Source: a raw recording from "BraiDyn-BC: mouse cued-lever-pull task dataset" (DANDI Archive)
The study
The archive links wide-field calcium imaging of mouse neocortex to behaviour over 15 sessions of learning to pull a lever for water. The same mice were also imaged at rest and, after training, under anaesthesia during sensory stimulation.

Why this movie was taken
It is one of many recordings, collected to add sensory-evoked activity to the dataset; it was not chosen for what it shows and may be uneventful. Head-fixed male VGluT1-Cre::Ai162 mouse VG1-GC#116, 123 days old, anaesthetised. GCaMP6s in excitatory neurons reports population calcium activity, not single cells, through the intact skull. Olfactory bulbs top, visual cortex bottom, left hemisphere left. Left panel: blue-excited fluorescence, fixed contrast. Right panel: blue minus violet dF/F against each pixel's 25th percentile in the clip, -4.4% (black) to +23.6% (white); some blood-flow signal may remain on vessels. Stimuli: right whisker pad 3.8-4.8 and 34.0-35.0 s; flashing light to left eye 14.6-15.6 and 42.1-43.1 s; white noise 25.5-26.5 and 52.6-53.6 s. Excerpt of 0-59.4 s, 199 frames about 0.3 s apart, each averaging 9 raw frames, so faster changes are blurred. Motion-corrected by the authors; bleaching not corrected. Scale not recorded; no behavioural video.

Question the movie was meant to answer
Where and when does cortical activity change under anaesthesia, and is any change related to the whisker, light or sound stimuli?

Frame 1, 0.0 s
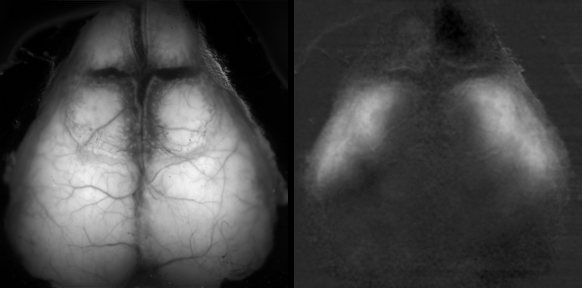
The film looks down on both hemispheres of an anaesthetised mouse's dorsal cortex, from the olfactory bulbs through frontal motor and somatosensory areas to visual cortex. Excitatory neurons carry GCaMP6s, so fluorescence rises as their spiking and synaptic drive bring calcium into cell bodies and neuropil; each point pools many cells. Blood vessels show dark because haemoglobin absorbs the light. Sensory signals normally reach cortex through thalamus, mostly crossing the midline, so the right whisker pad should drive left barrel cortex and the left eye mainly right visual cortex; auditory cortex lies at the far lateral edge. The experiment asks whether these routes still evoke responses against the activity that anaesthetised cortex generates itself.

That internal activity is already under way. Nearly 4 s before the first stimulus, excitatory populations are strongly active in matching oblique bands on both sides, from anterolateral frontal cortex back into lateral, probably orofacial and forelimb, sensorimotor cortex. Medial and posterior cortex, including visual areas, sits near baseline. Such symmetry suggests a spontaneous event coordinated through callosal or shared thalamic input, probably an active phase of the slow rhythm known under anaesthesia. One frame cannot show whether it is rising or decaying. The right olfactory bulb is below its baseline, which could be neural or haemodynamic.

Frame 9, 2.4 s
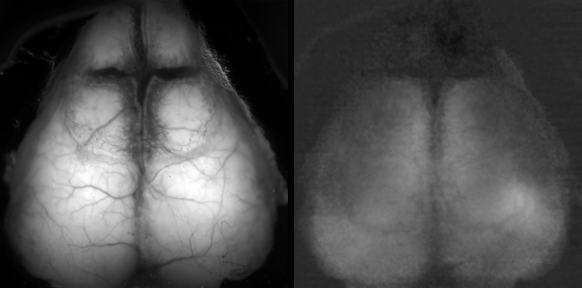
The cortex moves from one spontaneous active phase to another, well before the whisker stimulus at 3.8 s. The frontolateral populations stay strongly active until about 0.3 s, then fade together over the next second or so. GCaMP6s releases calcium slowly, so their firing probably fell earlier than the signal suggests.

As they fade, excitatory cells in left posterior, mainly visual, cortex become active by 0.9 s. The right side and medial cortex follow by 1.5 s, and by 2.1 s activity covers most of both hemispheres. This order suggests a slow wave that started at the back and spread through corticocortical, callosal or thalamic links, although 0.3 s sampling cannot exclude areas being recruited separately.

Left posterolateral cortex, around barrel cortex, dipped below baseline near 1.2 s, perhaps a silent phase or residual blood signal. At 2.4 s the strongest activity is in right posterolateral cortex, probably near barrel cortex, so symmetry is only partial. This moving background could mask or mimic a whisker response.

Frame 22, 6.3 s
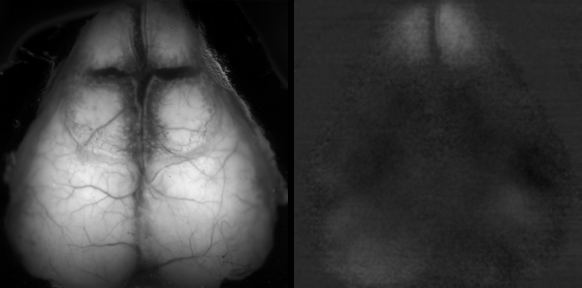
Cortex goes through another active phase that straddles the whisker stimulus, then falls quiet. The 2.4 s wave has fallen to about half or less by 3.0-3.3 s, but populations on both sides are rising again by 3.6 s, as the 3.8 s stimulus approaches, so this phase probably began spontaneously.

By 4.2 s, during the stimulus, excitatory populations are active across both hemispheres. Left lateral cortex, probably including barrel cortex, gains on the right: it starts no higher than the right at 3.6 s, reaches about 14% against 11% at 4.5 s, and stays ahead as everything fades from 4.8 s. Left posterolateral cortex also closes a gap of about 4 points. That fits crossed whisker input adding to a wave already under way, although right posterolateral cortex is strongly active too and a wave could lean left by chance; the 34 s repeat is a further test.

By 6.3 s most of cortex is near or below baseline, probably a silent phase, lowest in right lateral cortex, where residual blood signal may contribute. Both olfactory bulbs rise with this cortical wave until about 4.8 s but decay far more slowly, so their signal only partly follows cortex; its cause is unclear.

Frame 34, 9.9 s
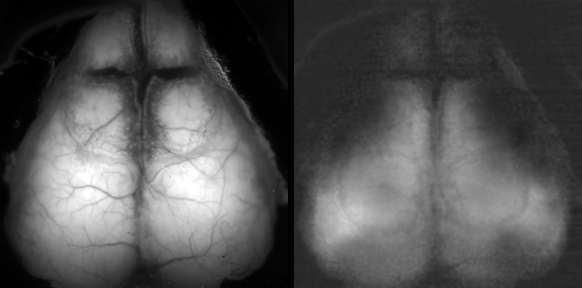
Cortex sinks into a deeper silent phase and then starts a new active phase with no stimulus, so this cycle is spontaneous. The 6.3 s lull was only its beginning. Visual cortex is briefly active at 6.6-6.9 s, more on the left, while frontal and lateral sensorimotor cortex falls; by 8.1 s nearly all of cortex is low. Fewer cells firing and calcium clearance probably explain most of this, though leftover blood-volume signal from the previous active phase may deepen the dip.

The left hemisphere leads the recovery. Its lateral, frontal and visual populations begin to rise together at 8.4 s while the right stays silent, and left visual cortex is strongest at 8.7 s. Medial and posterior areas of both hemispheres join by 9.3 s. The start is therefore one-sided more than strictly posterior. By 9.9 s activity is strongest in posterolateral cortex, especially left, near barrel cortex, and still climbing, while anterolateral cortex remains quiet. Such left-leaning activity without whisker stimulation weakens the case for an evoked response at 4.2 s. The olfactory bulbs continue their slow decline through this, the right more than the left.

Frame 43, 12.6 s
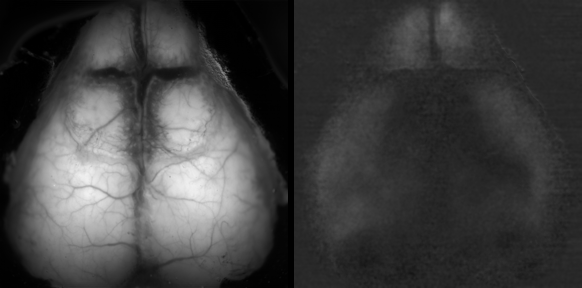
Cortex completes this spontaneous active phase and falls silent again with no stimulus given. Posterolateral activity builds until 10.5 s, to about 23% on the left and 20% on the right, the strongest phase so far. These foci lie near posterior barrel cortex and may include neighbouring auditory or temporal areas. Parietal, medial and visual populations peak at the same time.

Anterolateral cortex stays quiet until about 11.1 s, then rises weakly to 12.0 s while medial and posterior areas fade. By 12.0 s mainly lateral bands remain above their surroundings, and by 12.6 s these are faint and medial and posterior populations are low. The order suggests a wave reaching anterolateral cortex last, so the bands at 0.0 s may have been the late stage of a similar, stronger wave. Falling spiking and calcium clearance probably explain the decline.

The olfactory bulbs rise from about 11.4 s as cortex falls, possibly following a separate rhythm or a delayed blood signal.

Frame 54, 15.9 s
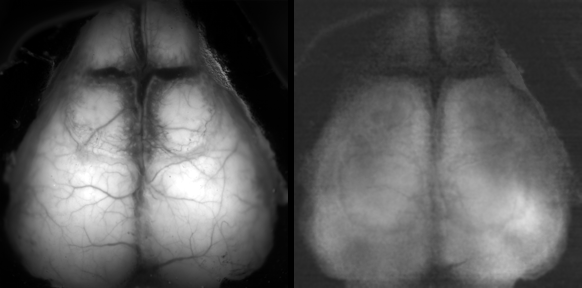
Right visual cortex now switches on during left-eye light, the clearest sign so far of a stimulus-evoked response. A spontaneous active phase precedes it: after near silence at 12.9 s, excitatory populations rise across both hemispheres by 13.8 s, strongest laterally, then decline by 14.7 s. Posterior visual patches, especially on the right, are barely recruited, so a posterior start is not a fixed rule for these waves.

At 15.0 s, within about 0.4-0.7 s of light onset, that low right patch and the visual cortex medial to it brighten by 2-4 points while left visual cortex hardly changes and the rest of cortex still falls. By 15.3 s the right side is well ahead and left visual cortex has begun to follow. This fits crossed retinal input relayed by thalamus. By 15.9 s activity peaks lateral to probable primary visual cortex, perhaps in higher visual or posterior barrel areas, and medial and left cortex have joined, possibly because the input triggered a wider wave. Activity keeps growing after the light ends at 15.6 s, which argues against simple light leakage. A chance spontaneous wave remains possible; the 42.1 s repeat will test this.

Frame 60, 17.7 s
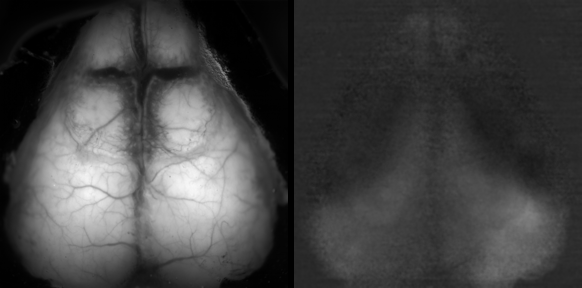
Cortex carries the wave that followed the light to its peak and then falls toward silence, with right posterior cortex the strongest throughout. Activity lateral to right primary visual cortex peaks at 16.2-16.5 s, over half a second after light offset. GCaMP6s lag explains part of that delay, but recurrent cortical or thalamocortical firing, or a response to light offset, probably adds to it. Left visual cortex, including the patch still low at 15.9 s, fills in by 16.5 s. Its later, weaker rise fits activity spreading from the right, perhaps through the callosum.

From 16.8 s all areas decline, consistent with reduced firing and calcium clearance. Anterolateral sensorimotor cortex, weakly recruited, reaches baseline or below first, especially on the right, while right posterior cortex is still faintly active at 17.7 s. This bias favours a light-linked wave. However, the brightest focus lies near the right posterolateral site active at 2.4 s without light, so the location alone does not prove a visual response.

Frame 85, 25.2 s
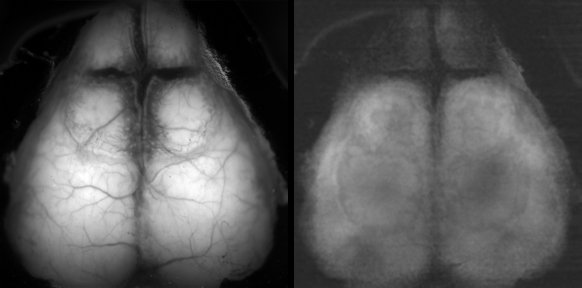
Cortex passes from a deep silent phase through a moderate wave into a strong, spontaneous anterolateral event and then a cortex-wide active phase, all before the white noise at 25.5 s. By 18.9 s the light-linked wave has gone, and at 20.1 s lateral sensorimotor cortex is lowest on both sides, probably through reduced firing, with possible residual blood signal.

Medial strips and posterior cortex recover first, at 20.4 s, and by 21.0 s a brief bilateral wave reaches about 6-8% in parietal, posterolateral and visual cortex. As it fades from 21.3 s, anterolateral populations grow into matching bands that reach about 18% at 23.4 s, while medial and posterior cortex falls near or below baseline. The bands far outgrow the wave before them, so my idea that those at 0.0 s were the tail of a stronger wave looks less likely; local recurrent or shared thalamic drive may sustain them.

Visual cortex on both sides is weakly active at 23.4 s and again from 24.3 s, when the bands are fading. By 25.2 s most of cortex is active and the bands are rising once more, so a second wave with a posterior start has joined them. Any auditory response must now be separated from this wave.

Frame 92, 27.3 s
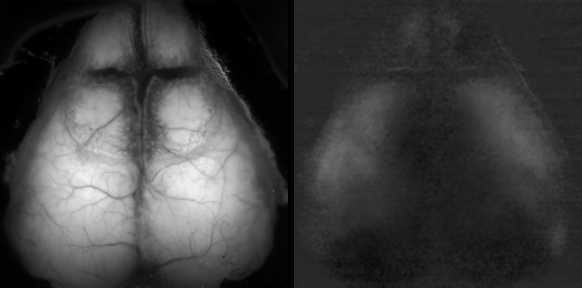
The cortex-wide active phase ends during the white noise, with no clear auditory response. Excitatory populations were already active almost everywhere at sound onset, 25.5 s. Medial and posterior cortex is fading by 25.8 s, while the anterolateral and lateral sensorimotor bands strengthen again on both sides until 26.1 s, with lateral cortex stronger on the left (about 17% against 12%). By 26.4 s activity is largely confined to lateral cortex, and by 27.3 s only weak bands remain. Less firing and slow calcium clearance probably explain the decline. These bands are now the tail of a wave that has covered most of cortex, which partly revives my first reading of 0.0 s: they can evidently arise either way.

The sound might have strengthened or prolonged lateral activity, but the bands were already rising before it, they lie largely anterior to auditory cortex, and a similar retreat occurred at 12.0 s without sound. A small focus at the far right posterolateral edge outlasts its surroundings from 26.4 s, possibly in auditory or temporal cortex. It has no clear left counterpart and could be an edge effect, so the 52.6 s repeat matters. The olfactory bulbs stay slightly raised and barely change as cortex falls.

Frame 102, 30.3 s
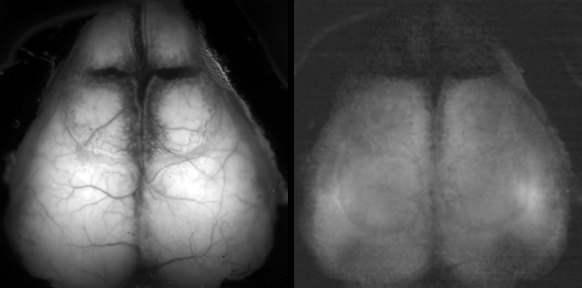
Cortex drops into a deep silent phase and then starts a strong active phase with no stimulus, so this cycle is spontaneous. By 28.8 s medial and posterior populations are well below baseline on both sides, while anterolateral cortex stays closer to it. Reduced firing and calcium clearance probably explain the fall, with possible residual blood signal. The right-edge focus has faded by 27.9 s, so nothing sustained follows the sound.

At 29.4 s excitatory cells near left barrel cortex lead. A matching right focus and most of medial cortex join by 29.7 s, and by 30.3 s activity is cortex-wide, strongest at the right focus. This abrupt recruitment suggests recurrent excitation coordinated through callosal or thalamic links. Posterior visual patches lag on both sides, so waves can also start laterally, contrary to my earlier emphasis on a posterior start.

Because the left focus lies near the expected whisker target, activity there at 34 s will need close timing to count as evoked.

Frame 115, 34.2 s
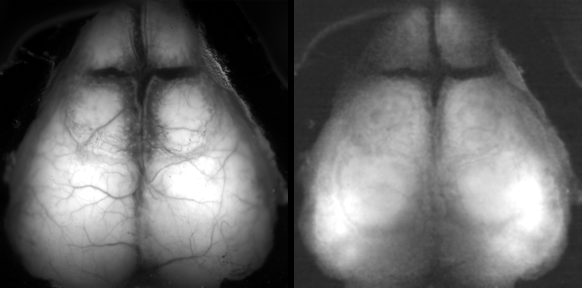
Cortex finishes one spontaneous active phase and starts a stronger one before the second whisker stimulus at 34.0 s, so this repeat is not a clean test either. Posterolateral foci on both sides peak near 30.9 s, while anterolateral populations are already falling. By 32.4 s most of cortex is near or below baseline, except weakly active posterior cortex, consistent with reduced firing and calcium clearance.

Posterior, medial and right lateral populations rise together from 32.7 s, and right posterolateral cortex is strongly active by 33.6 s, without stimulation. Left lateral cortex, probably including barrel cortex, climbs alongside, and most of its rise also comes before the stimulus: it reaches about 13% at 33.6 s and 17% at 34.2 s, with its steps shrinking rather than jumping at whisker onset. Left posterolateral cortex, which trailed the right by about 4 points at 33.6 s, has nearly drawn level by 34.2 s, so a small crossed whisker contribution is possible. Both posterolateral foci now reach the display ceiling, which limits comparison. Retrosplenial and medial visual areas fade meanwhile, so recruitment is shifting laterally rather than strengthening everywhere.

The olfactory bulbs rise from about 31.2 s as cortex falls, and keep rising as it recovers, so they do not simply oppose it.

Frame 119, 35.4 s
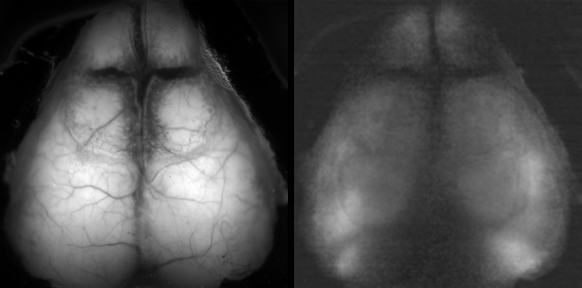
Cortex begins to wind down its active phase while the whisker stimulus is still on, but not evenly on the two sides. The left posterolateral focus, near posterior barrel cortex, had trailed its right partner before the stimulus; it now fades more slowly, moves ahead by 34.5 s and holds about 13% against 9% at 35.4 s. That shift is the direction expected of crossed input from the right whisker pad. The lateral strip in front of it does the opposite: the right keeps climbing to about 34.5-34.8 s and stays well above the left, which fades from 34.5 s. Whisker drive can therefore explain only the posterior focus, and the wave itself could still have produced the difference.

Activity retreats region by region. Retrosplenial and medial visual cortex go low first, then the rounded medial, probably somatosensory, territories dim. Posterolateral visual patches stand out by 34.5 s, larger on the right, where signal rises while nearby posterolateral cortex falls, and outlast most other areas. No light was given, so late visual firing is part of these spontaneous waves, which slightly weakens the case that right-sided persistence at 17.7 s was light-driven. Slow calcium clearance probably prolongs the fade.

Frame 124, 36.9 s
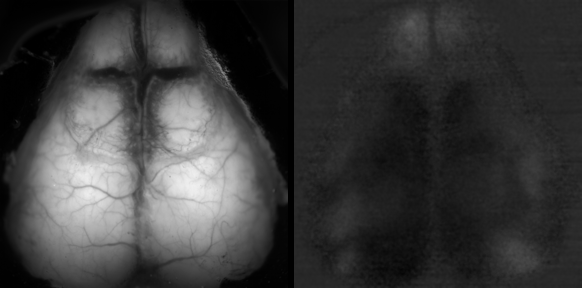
Cortex drops from the last remnants of the active phase into a silent phase, with no delayed response or rebound after whisker input ended at 35.0 s. The left posterolateral focus keeps a small lead over the right but loses it to near nothing by 36.9 s, so any whisker-driven part does not outlast the wave. The right lateral strip stays above the left throughout.

The remaining foci, in lateral cortex and the posterolateral visual patches, dim in place over about 1.5 s without spreading. That looks more like slow calcium clearance after firing has fallen than a travelling wave. The visual patches, especially the right one, outlast other areas here probably because they peaked later and higher, at about 34.5 s. Medial frontal and medial visual cortex fall lowest by 36.6-36.9 s, clearly below baseline, probably through reduced firing, with possible residual blood signal.

The olfactory bulbs stay raised until about 36.3 s, then decline. The right fades more, leaving the left brighter, so even the two bulbs are not fully coupled.

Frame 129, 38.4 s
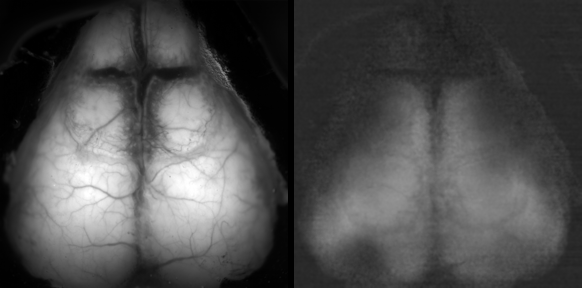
Cortex starts another active phase from its silent phase, this time from the clearest single origin so far. It begins more than 2 s after whisker input ended and well before the next light, so it is probably spontaneous. Excitatory cells in left parietal cortex, probably near trunk somatosensory or posterior parietal areas, rise faintly at 37.2 s and form a compact focus by 37.5 s, while a matching right site is barely visible. By 37.8 s activity spreads around the focus and the right side joins. By 38.4 s it fills posterolateral cortex and the medial strips running forward to frontal cortex on both sides.

Local recurrent excitation probably ignites the focus, with horizontal, callosal or thalamic links recruiting the rest. Anterolateral cortex stays low, as does a left visual patch, perhaps because these circuits are less excitable or recruited later. With posterior and lateral starts seen earlier, the origin evidently varies between cycles.

The olfactory bulbs fall as cortex rises, the right dipping below baseline at 38.1 s.

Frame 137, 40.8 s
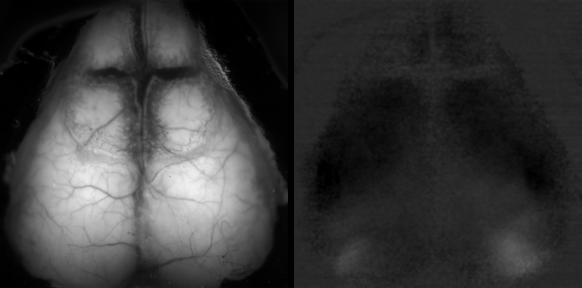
Cortex completes this spontaneous active phase with visual cortex firing last, then falls toward silence before the 42.1 s light. Excitatory populations peak broadly near 38.7 s; by 39.3 s medial and parietal areas are fading, yet the right posterolateral visual patch has brightened further. Part of the left visual area that was low also brightens, more weakly. Rising while neighbours fall requires new calcium entry, so late firing is real in this cycle, not just slow clearance. These circuits may be recruited late through corticocortical or thalamic links.

From 39.6 s both patches dim in place and are the main activity left at 40.8 s, the right one stronger. This right bias without light further weakens the case that right-sided persistence at 17.7 s was light-driven.

Anterolateral cortex, never clearly recruited, sinks below baseline with lateral sensorimotor cortex on both sides, probably through reduced firing plus possible residual blood signal. The right olfactory bulb dips most around 39.6-39.9 s, then partly recovers.

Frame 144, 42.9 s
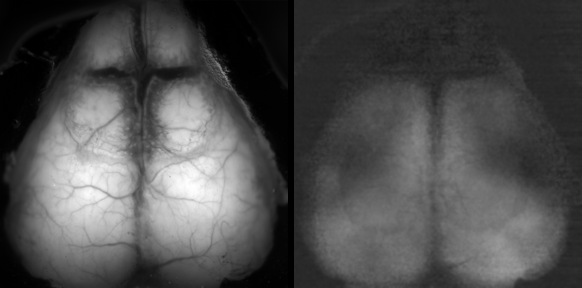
Cortex leaves a deep silent phase just as the left-eye light begins at 42.1 s, the cleanest stimulus test so far. The visual patches fade until 42.0 s, when most populations are at or below baseline and only a faint right posterior remnant persists. By 42.3 s excitatory cells rise across posterior, mainly visual, cortex on both sides. By 42.6 s activity extends through parietal and medial strips toward frontal cortex, and by 42.9 s anterolateral cortex has joined, while lateral somatosensory areas lag.

Timing and posterior origin fit retinal input through thalamus igniting a wave in rested cortex. However, left visual cortex starts as early and as broadly as right, so a simple crossed response is not shown; stray light in the right eye, rapid callosal spread or a spontaneous posterior start could explain this. Right visual cortex becomes strongest by 42.9 s, but it shows that bias without light too. Two trials now support a light response, though with cycles this frequent, coincidence remains possible.

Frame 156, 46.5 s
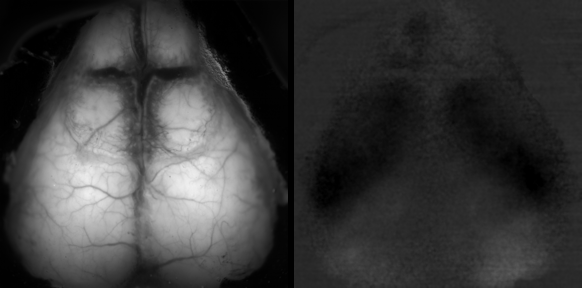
Cortex finishes the wave that followed the light, then produces a second event confined mainly to posterior cortex. At 43.5 s, just after light offset, right posterolateral visual cortex is the strongest site while retrosplenial and medial visual populations already fade. By 44.7 s most areas are low, with right visual cortex still raised.

At 45.0-45.3 s visual cortex brightens again on both sides, equally, to about 10%. On the left this matches or slightly exceeds its level in the light-linked wave, and it rises from about 3%, so this is new calcium entry rather than slow clearance. The event is smaller in extent, not in local strength. Lateral sensorimotor cortex stays silent or sinks meanwhile, so the event fails to recruit it, perhaps because those circuits are still refractory. It could be a rebound about 2 s after light offset, but a similar posterior event came at 6.9 s without light, and none was noted after the first flash.

By 46.5 s only faint visual remnants persist, right stronger. Right lateral cortex is among the lowest areas though one part was barely recruited, so its dip is not simply the aftermath of strong local firing; residual blood signal may contribute.

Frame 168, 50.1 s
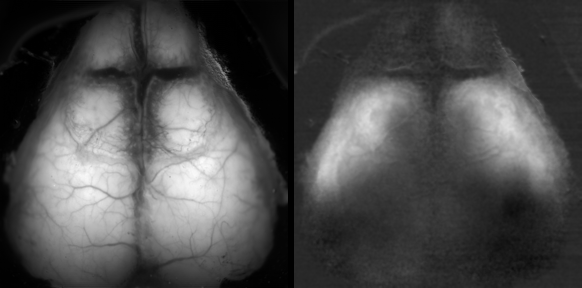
Anterolateral cortex ignites on its own, about 4.5 s after the light ended and before the 52.6 s noise, so this event is probably spontaneous. Lateral sensorimotor populations are deeply silent at 47.1 s, rise past baseline by 47.7 s alongside weak posterior visual activity, and form matching bands by 48.3 s. The bands strengthen steadily to about 18% on both sides at 50.1 s. Until 49.5 s medial and posterior cortex falls below baseline, perhaps through withdrawn excitatory drive or inhibition, with possible residual blood signal.

A deep lateral lull also came before the 22.8 s bands, with a moderate wave in between; here the bands grow with almost no wave before them. Growth from silence supports local recurrent or shared thalamic drive rather than the tail of a wave. The skull and vessels do not shift measurably, so movement does not explain the signal; whether the face moved is unknown.

By 50.1 s the bands are at their strongest and widen medially, while left visual and parietal populations recover to or just above baseline, perhaps starting a wider active phase as at 25.2 s.

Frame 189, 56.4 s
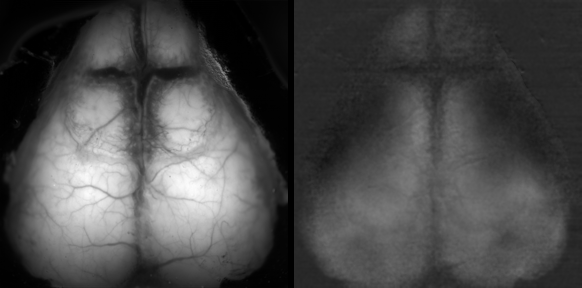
The anterolateral event spreads into a partial wave and fades before the second noise (52.6-53.6 s), which then evokes no clear auditory response. By 51.0 s the bands have recruited medial frontal cortex and much of sensorimotor cortex, strongest at their lateral ends (about 17%). Parietal and posterolateral populations follow at about 8-9% by 51.3 s, and visual cortex only reaches about 3-6%. An anterior event can therefore spread backward, probably through horizontal and callosal links, losing strength before visual cortex. By 52.2 s mainly weak lateral activity remains.

During the noise, from 53.1 s, excitatory populations rise modestly across somatosensory and parietal cortex on both sides, then peak at 54.0 s in posterolateral foci, parietal cortex and medial strips, while the visual patches stay low. Sound could have triggered this weak wave, but it does not start at the auditory edge, and similar foci formed at 10.5 and 30.3 s without sound. The right-edge focus of 27.3 s does not clearly recur, so an auditory origin for it looks less likely.

Cortex is nearly silent by 55.2 s. A small focus near right barrel cortex then appears at 55.5-55.8 s, joined by medial and posterior populations. By 56.4 s these are active on both sides, now including visual cortex, while anterolateral cortex stays near baseline, probably another spontaneous cycle.

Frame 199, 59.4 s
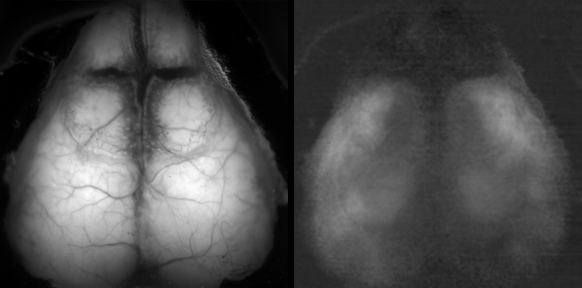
Cortex completes this active phase as a two-step wave that ends in anterolateral cortex, more than 3 s after the last sound, so it is probably spontaneous. Parietal, somatosensory and posterolateral populations strengthen on both sides by 57.0 s. Lateral and posterolateral cortex and the medial strips ease slightly at 57.3 s while parietal cortex does not, and then all surge by 57.9 s. The right visual patch stays low; the left rises further, to about 8% at 58.2 s, still well below its neighbours, so visual cortex is only partly recruited.

By 58.5 s a focus near left posterior barrel cortex is strongest, at about 20% against 12% on the right with no whisker input, and frontal cortex is filling in. At 59.4 s anterolateral bands are bright on both sides while earlier areas have faded. Rising as neighbours fall requires new calcium entry, so these circuits fire late here, perhaps through horizontal or thalamic recruitment. This supports my late-stage reading of the 0.0 s bands, though the bands at 48.3 s arose alone.

Across the clip, internally generated cycles dominate. A light response and a left-sided whisker contribution both fit the data but cannot be proved from two trials each; a sound response has no support.

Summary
Excitatory populations across dorsal cortex repeatedly switch between active and silent phases, probably the slow-wave state known under anaesthesia. Recurrent excitation probably ignites each phase, while callosal, horizontal or thalamic links recruit the rest, usually both hemispheres within about a second. GCaMP6s lag prolongs the apparent decay.

Sixteen peaks of cortex-wide signal occur in the minute, typically 3-4 s apart, with varying origin and route. Activity begins in left visual cortex at 0.9 s, across the left hemisphere at 8.4-8.7 s, near left barrel cortex at 29.4 s and in left parietal cortex at 37.5 s. Some phases become cortex-wide (25.2, 30.3, 34.2 s). Others stay mainly posterior (45.3 s) or are dominated by bilateral anterolateral bands (22.8, 48.3 s). Final recruitment also varies: the right visual patch fires late at 39.3 s, anterolateral cortex at 59.4 s. Silent phases are deep at 8.1, 20.1, 28.8 and 42.0 s, although residual blood signal may exaggerate the dips.

Stimuli enter this changing background. They bias where and when waves grow more than they create separate responses.

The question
The movie answers partly. It shows clearly where and when activity changes: nearly everywhere, mostly in internally generated cycles that also run without stimuli.

Light has good support. Right visual cortex alone rises at 15.0 s, 0.4-0.7 s after onset, fitting crossed left-eye input. At 42.3 s posterior cortex rises from near silence just after onset, but on both sides together. Slow waves triggered by light are known to start posteriorly and spread forward (PMC9722264). In four anaesthetised recordings of this dataset (three mice, including this one), right visual cortex gained on left after light more than at random times (eight flashes, p about 0.001), though not on every flash.

A crossed whisker contribution is likely but small. Both stimuli met waves already rising (3.6, 33.6 s), yet left lateral or posterolateral cortex gained on its right partner each time. Across the same four recordings, left barrel cortex gained on right after all eight whisker stimuli tested, which random times did not reproduce in 20,000 draws; light and sound gave no such shift. In this clip alone, two trials on moving waves prove little.

Sound gave no clear auditory response (25.5-27.3, 53.1-54.3 s); far-lateral auditory cortex is poorly seen.

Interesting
1. Anterolateral cortex can activate bilaterally while medial and posterior cortex stays low (0.0, 22.8, 48.3 s). It may form a semi-independent orofacial-motor circuit, and the roughly 25 s spacing could be an infraslow rhythm. I am confident of the pattern, which also appears in another session of this mouse, but not of the rhythm from three events. Longer recordings with facial video, electromyography and thalamic electrodes would test both.

2. Stimulus effects may show best as a difference between hemispheres, because the slow waves are largely shared by both. The difference is not specific by itself: left barrel cortex leads without stimulation at 58.5 s, and the right visual patch exceeds the left at 39.3 s, although neither visual side is favoured overall. Many trials sorted by time since the last wave, with whiskers and eyes stimulated on each side, would test it. Responses in this state are more variable within about 2 s of a spontaneous wave (PMC9722264).

3. The olfactory bulbs follow cortex loosely and late (correlation about 0.5 at a lag near 0.6 s). They rise with the 4 s wave but outlast it, and sometimes move against cortex (11.4, 38.4 s); the two bulbs can also differ (36.9 s). Breathing-linked activity or slow blood flow could explain this. I am unsure which. Respiration recording, separate violet traces and GCaMP-negative controls would help distinguish them.

